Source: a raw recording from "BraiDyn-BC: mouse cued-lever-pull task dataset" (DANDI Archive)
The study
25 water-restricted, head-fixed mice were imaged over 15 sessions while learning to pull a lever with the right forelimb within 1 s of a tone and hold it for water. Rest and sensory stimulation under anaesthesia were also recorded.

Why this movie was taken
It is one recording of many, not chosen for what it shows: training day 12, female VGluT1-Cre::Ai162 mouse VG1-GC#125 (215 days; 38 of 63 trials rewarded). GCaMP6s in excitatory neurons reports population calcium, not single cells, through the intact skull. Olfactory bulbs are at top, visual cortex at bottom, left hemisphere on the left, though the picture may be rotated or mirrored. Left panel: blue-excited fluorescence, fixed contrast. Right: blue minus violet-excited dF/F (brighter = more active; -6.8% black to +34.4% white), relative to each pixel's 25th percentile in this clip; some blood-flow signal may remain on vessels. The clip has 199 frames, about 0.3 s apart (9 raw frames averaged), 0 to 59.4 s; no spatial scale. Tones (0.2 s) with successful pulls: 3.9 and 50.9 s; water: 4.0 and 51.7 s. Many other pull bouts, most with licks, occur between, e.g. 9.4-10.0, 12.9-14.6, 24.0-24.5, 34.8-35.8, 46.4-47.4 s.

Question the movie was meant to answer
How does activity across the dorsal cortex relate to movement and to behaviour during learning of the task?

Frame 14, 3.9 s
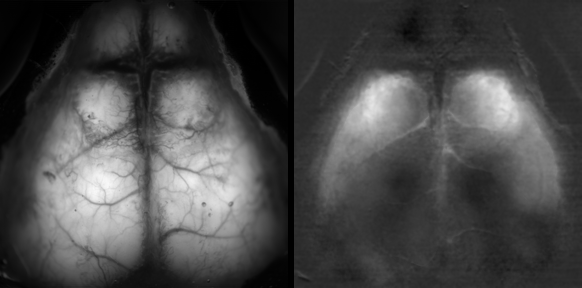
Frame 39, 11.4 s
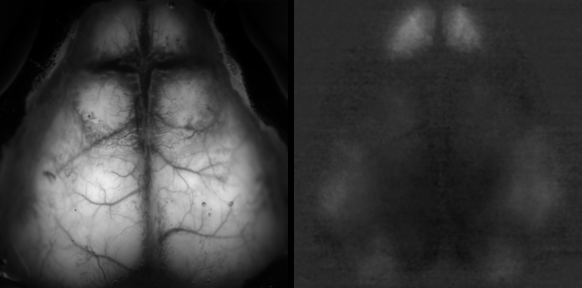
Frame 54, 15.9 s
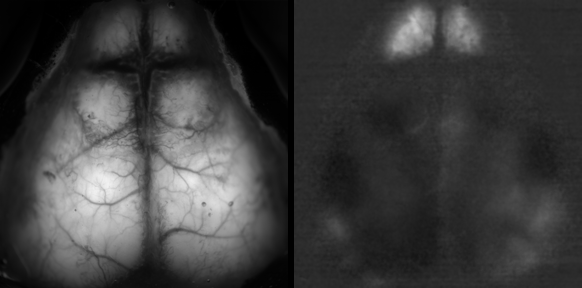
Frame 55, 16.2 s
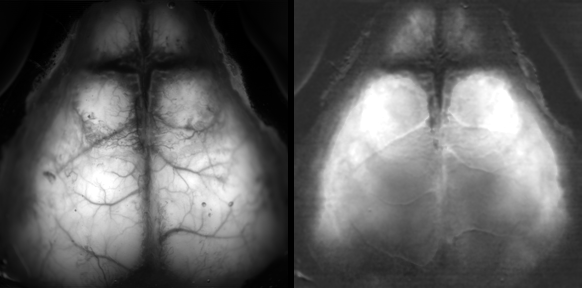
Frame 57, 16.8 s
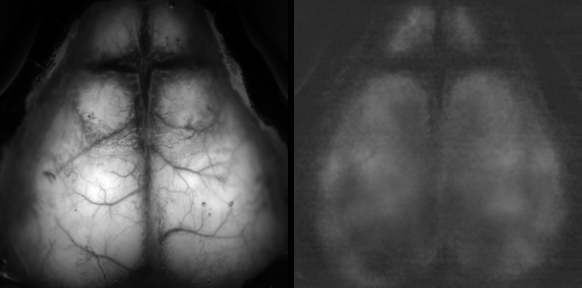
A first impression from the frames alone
Frontal surges seem to come in two spatial types, not one. The notes treat the surges as one repeating front-to-back event. The close-ups differ. At 3.9, 16.2 and 20.1 s the anterolateral crescent is strongest and a rounded medial frontal zone is clearly dimmer. At 21.6 and 27.3 s, and more evenly at 45.0 s, that rounded zone is filled and holds or shares the peak. The crescent events coincide with or lie close to licking; 21.6 s has a pull without licks and 45.0 s has neither. 27.3 s has both and looks mixed. In other mice anterolateral frontal cortex is linked to lick planning, so the crescent type may be orofacial and the filled type limb, postural or arousal-related. This could explain why surge size does not follow pull duration. Six events is few, and display clipping at 16.2 and 27.3 s hides the true peaks.

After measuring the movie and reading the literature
Frontal bursts vary in shape; lick link unproven
Brief bursts of activity at the front of this mouse's cortex are sometimes strongest at the outer edge and sometimes fill the frontal area, but the shapes grade into each other and the outer-edge shape also appears in a rest recording with no licks, so it cannot be read as a marker of licking.

Two tests the claim needs could not be run: face and paw video around each surge, and maps at the original 30 Hz. Everything here comes from one mouse, three one-minute excerpts and 0.3 s averages.

The first reader saw that the frontal surges do not look alike. That is correct for 6 of 6 surges. From the unclipped fluorescence, the anterolateral edge leads the medial zone by 6 to 10.5 percentage points at 3.9, 16.2 and 20.1 s; the medial zone leads by about 4 at 21.6 and 27.3 s; 45.0 s is even. The medial lead is weaker: it vanishes with one of five ROI pairs. The next frame keeps the bias in the five biased surges, yet later frames reverse in some, including 3.9 s. Averaging nine raw frames could therefore hide a fast sequence. Display clipping and blood flow cannot explain the difference, since both signals agree.

Two discrete types are not shown. For peaks above 10% the shape index fits one component in 10 of 10 settings with the minimum or percentile baseline. Against this, a third baseline favours two components, where the second is 2 to 4% of peaks, and whole-map components mildly favour two. The 17 largest surges are inconclusive. Some surges resemble both extremes.

The lick reading is not supported, though not excluded. In a rest movie with no recorded licks or pulls, 7 of 18 peaks above 10% are crescents, against 7 of 29 in the task, and three match the task crescents at r 0.84 to 0.91. In the task, 20 of 27 lick peaks have no crescent. Licking raises both zones by about 7.5 points without shifting their balance; that test would usually detect a shift of 1.5 points but not 1 point. Against my reading, lick peaks lean towards the crescent in 15 of 15 settings, nominally significant in 6, with only four non-lick peaks for comparison.

My reading is graded recruitment of neighbouring frontal territory. Its cause is untested. The nearest paper, PMC10255067, shows that anterolateral cortex overlaps the rostral forelimb area and is active with both licking and pulling, so a mixed origin is unsurprising.

One caution: this mouse's largest steps reach 27 to 37 points in one frame in all three movies, against 9.5 to 13 in three movies of two other mice. Being bilateral and anterior, they resemble epileptiform events of some GCaMP6 lines (PMC5604087). The authors report none, amplitudes form a continuum, and this excerpt cannot decide.

The source paper's Fig. 7 caption describes pull-aligned averages; the passages read do not sort single surges.

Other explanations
1) Crescent = orofacial, filled = limb or arousal. About 15%. For: 3 of 3 named crescents touch a lick; task bias above. Against: rest crescents without licks; 20 of 27 lick peaks lack a crescent; no frame-wise shift; lick bouts at 4.8-5.4 and 19.5-19.8 s with no crescent. Needed and not runnable: face video. Jaw movement without spout contact would rescue it.
2) Hypersynchronous GCaMP-line events with varying focus. About 20% for some of the largest; can coexist. For: largest 0.3 s steps 27-37 points in all 3 movies of #125, 9.5-13 in 3 of 3 movies of the other mice; widths of the largest about 0.5-0.8 s; bilateral, antero-lateral. Against: authors report none (Fig. S2a,b); amplitude continuum; many coincide with movement. Needed: 30 Hz width-prominence plot or LFP.
3) Successive phases of one event. About 12%: next-frame sign holds in 5 biased surges, but later reversals occur and sub-0.3 s order is open.
4) Two discrete types unrelated to licking. About 15%.
5) Clipping, blood flow or registration. <5%: two signals agree; registration r 0.89 and 0.92.

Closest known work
Nearest: PMC10255067 (opened, passages): mouse ALM units during spontaneous licking and handle pulling; ALM partly overlaps the rostral forelimb area. Same: lick and forelimb signals share anterolateral cortex. Differs: spikes, not maps of spontaneous surges.
PMC8285666 (opened, passages): wide-field imaging separates tongue/jaw cortex, ALM and whisker M2 in a delayed-lick task; trial averages.
PMC10073205 (opened, passages): optogenetically evoked forelimb movements with discrete rostral, caudal and lateral frontal maps; evoked, not spontaneous.
PMC5604087 (opened, passages): brief, bilateral, antero-lateral epileptiform events in GCaMP6 lines (1 of 5 Slc17a7;Camk2a-tTA;Ai93 mice); Ai162 not seen in the passages read.
Left as new: only the graded lateral-medial balance of single surges in one mouse, also at rest.

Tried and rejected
Clipped right panel alone; phase explanation (partly rejected); lick and pull frame and onset contrasts with circular-shift nulls, later given an injection power test; lick-window padding and amplitude cuts; 5 ROI pairs x 3 baselines for index, lick AUC and mixture models; mixture fits on all peaks, driven largely by small peaks where the ratio is unstable; searches. A check's lick window missed contacts at a frame edge (day 10, 41.7 s); checks use wider ones. Correction to my first version: task-rest crescent correlations are 0.84-0.91, not up to 0.94.

